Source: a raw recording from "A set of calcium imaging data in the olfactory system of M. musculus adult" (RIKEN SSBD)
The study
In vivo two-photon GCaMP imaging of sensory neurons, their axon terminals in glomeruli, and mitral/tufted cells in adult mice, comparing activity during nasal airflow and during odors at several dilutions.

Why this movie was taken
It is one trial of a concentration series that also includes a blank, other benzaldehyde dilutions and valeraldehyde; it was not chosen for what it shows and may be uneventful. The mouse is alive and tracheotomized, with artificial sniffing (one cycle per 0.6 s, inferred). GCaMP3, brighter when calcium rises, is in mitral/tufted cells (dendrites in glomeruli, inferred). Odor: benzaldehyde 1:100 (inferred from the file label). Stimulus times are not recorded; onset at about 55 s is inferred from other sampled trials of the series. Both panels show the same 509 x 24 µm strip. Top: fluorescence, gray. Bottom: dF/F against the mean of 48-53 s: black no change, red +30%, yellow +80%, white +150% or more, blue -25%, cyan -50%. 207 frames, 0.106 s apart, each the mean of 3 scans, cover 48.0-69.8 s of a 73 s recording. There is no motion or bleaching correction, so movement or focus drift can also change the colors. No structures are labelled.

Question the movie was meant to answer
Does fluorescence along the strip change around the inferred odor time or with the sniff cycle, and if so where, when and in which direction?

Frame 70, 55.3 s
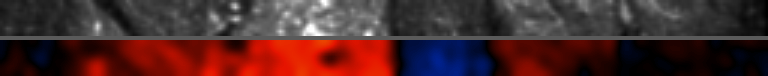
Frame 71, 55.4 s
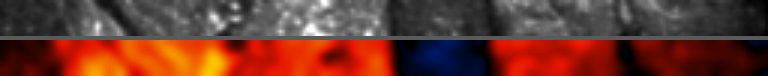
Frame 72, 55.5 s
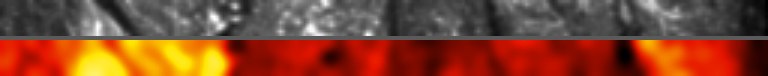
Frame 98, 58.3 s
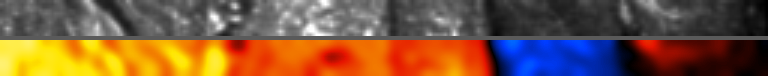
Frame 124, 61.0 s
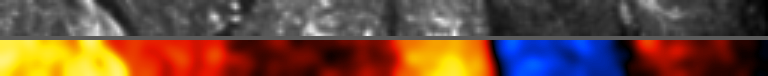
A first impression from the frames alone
Brief early excitation followed by flat suppression that abolishes the sniff rhythm and outlasts the probable odor by about 8 s. Seen: this territory cycled with each sniff before the odor and rose to about 25% at 55.4 s. It turned down about 0.2 s before its usual peak, fell below its mean by 55.8 s and stayed about 20-22% down with no visible pulse to 69.8 s. The odor-end switch near 61.2 s, which visibly affects other territories, leaves it unchanged. Inference: the sequence fits a short burst cut off by strong inhibition, or an odor that first activates and then blocks or desensitizes the receptors that carried the sniff response. Not responding to odor removal is hard to explain by inhibition driven by ongoing activity elsewhere, because much of that activity declines.

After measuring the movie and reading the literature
Strong odor silences one glomerulus's sniff rhythm
In one glomerulus-sized patch of one mouse's olfactory bulb that pulsed with every sniff, benzaldehyde caused a short calcium burst and then erased the pulse in 2 of 2 single trials; the silence lasted to the end of the movie at the stronger dose and began to lift at the weaker one, and its cause was not tested.

The cause of this silence cannot be settled from these movies: sensory terminals were not imaged, nothing was blocked, and each condition is one trial in one mouse. What is seen is clear.

A patch about 75 um wide, probably mitral/tufted dendrites of one glomerulus, pulsed with each artificial sniff at 1.67 Hz, amplitude 14% of its mean. With benzaldehyde 1:100 it rose to +41% (gray panel) at 55.41 s, turned down about 0.2 s before the next expected peak, and stayed below baseline from 55.94 s. Its rhythm then fell to 1%, 3% and 7% of normal fractional size in three successive windows, and 0 of 18 sub-blocks kept it. The fit recovers a small injected rhythm. Drift was at most 0.3 px, and frame averaging passes about 95% of the rhythm, so projection, averaging and excerpting do not explain it. The excerpt does end before recovery.

Of 16 territory-trials with a measurable rhythm before odor, 2 lost it to 10% or less both during and after the odor: this patch with each benzaldehyde dose. Only this trial was still at that level at the end; at 1:300 the burst was longer and the rhythm had returned to 20%. Valeraldehyde left 65-94% of the rhythm. The blank kept it too, but is not a clean control, since its tuft was suppressed from 55 to 61 s.

The first reader argued that inhibition driven by activity elsewhere should lift at odor end. That is weak, because left and middle territories stayed about 58% and 43% above baseline. Valeraldehyde 1:900 is the better test: similar visible activity, yet this patch pulsed. Inhibition from the visible field in general is not enough; a specific or unseen source remains possible.

I lean to lost sensory drive (45%) over bulbar inhibition (38%). The dose trend favors it, on two trials. Against it, burst size does not predict silence: valeraldehyde gave an equal burst at 1:8100 and a larger one at 1:900 without silencing. That fits receptor inhibition better than a block following excitation. Also against it, another territory shows rhythm loss that lifts at odor end. A GCaMP3 floor probably adds to the flatness, although a rhythm of 1.3 is visible at similar brightness in the blank.

The nearest paper opened, PMC8059884, reports biphasic and suppressed glomeruli with matching falls in glutamate. What is left is the loss of an airflow rhythm that outlasts the odor, in one glomerulus. The source paper could not be read; Figure 6 or S6 may plot it. It is a new example of a known kind.

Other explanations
1. Inhibition inside the bulb, feedforward or from specific (perhaps unseen) glomeruli. About 38%. For: the right territory at 1:300 falls to 28% of its rhythm during odor and returns to 70-90% afterwards; published mitral/tufted suppression survives GABA-B block (PMC8578712) and later-activated outputs are suppressed (PMC12236928). The first reader's objection is weak: at 66-69.9 s left and middle territories are still about 58% and 43% above baseline. Against: no release at odor end here; rhythm kept in valeraldehyde 1:900.

2. Rhythm hidden below what GCaMP3 reports. About 12% as the whole story and probably a contributor. For: plateau (31.4) is near the lowest level seen in this territory (29.6-30.6 in the blank); the near territory also settles at 28-30 with its rhythm cut to 22-49% after odor in 3 trials. Against: in the blank this territory at 30.6 still shows 1.29±0.15, and at 35 in valeraldehyde 1:8100 shows 2.4-3.0. Brightness across trials is only roughly comparable because the field shifts up to about 7 px.

3. Movement, focus or spill. About 3%. Against: shifts no more than 0.3 px; burst uniform over the territory (+0.31 to +0.47) and falling to +0.03 over the border spot; near neighbor at the low point of its cycle.

4. Airflow or valve change. About 2% for the silence, since other territories keep pulsing. But the blank has valve-time changes (tuft -28% or more with 60% of its rhythm; this territory up to +22%), so part of the burst could be a valve effect.

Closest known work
Nearest: PMC8059884 (opened, passages read). Glutamate and calcium imaging of mitral/tufted glomeruli: biphasic excitation-suppression in 3.5% and pure suppression in 7.2% of glomerulus-odor pairs, more adaptation at higher dose, suppressed calcium nearly always with reduced glutamate. Left as new: loss of an airflow-locked rhythm that outlasts the odor by about 8 s, in one glomerulus and one trial, with partial return at a lower dose. I read passages, not whole papers, so an unreported-by-me example may exist there.

PMC11908152 (opened): nearly half of mitral/tufted glomeruli respond less as dose rises further, explained by inhibition. Same: smaller burst at 1:100 than 1:300. Differs: amplitude, not rhythm loss.

PMC12236928 (opened): later-activated outputs suppressed by earlier glomeruli, including with benzaldehyde (labelled BENZ). Differs: cells, 1 s odor.

PMC8578712 (opened): suppression persists under GABA-B block; supports the bulbar rival.

PMC7198493 (opened): OMP-lacking sensory neurons burst then fall silent to odor and mechanical stimuli. Differs: mutant; heterozygous cells kept firing.

PMC4585128 (opened): 30 s odor reduces glomerular responses for minutes, of peripheral origin. Differs: test odor pulses, not airflow rhythm.

PMC7335155 (opened): receptor antagonism and inhibitory responses in sensory neurons; cites Inagaki et al. 2020, not read.

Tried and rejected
Drift or focus. Light spill as the source of the burst. Fit unable to see a small rhythm: injected rhythms recovered. Rhythm at normal fractional size: expected 4.4, found 0.03-0.30. Out-of-phase parts cancelling: 0 of 18 blocks pulse. Frame averaging erasing it: about 95% passes. Whole-field airflow failure: other territories pulse. Burst size as predictor of silence: rejected, it does not order the trials. Declining activity elsewhere as an argument against inhibition: only partly true.

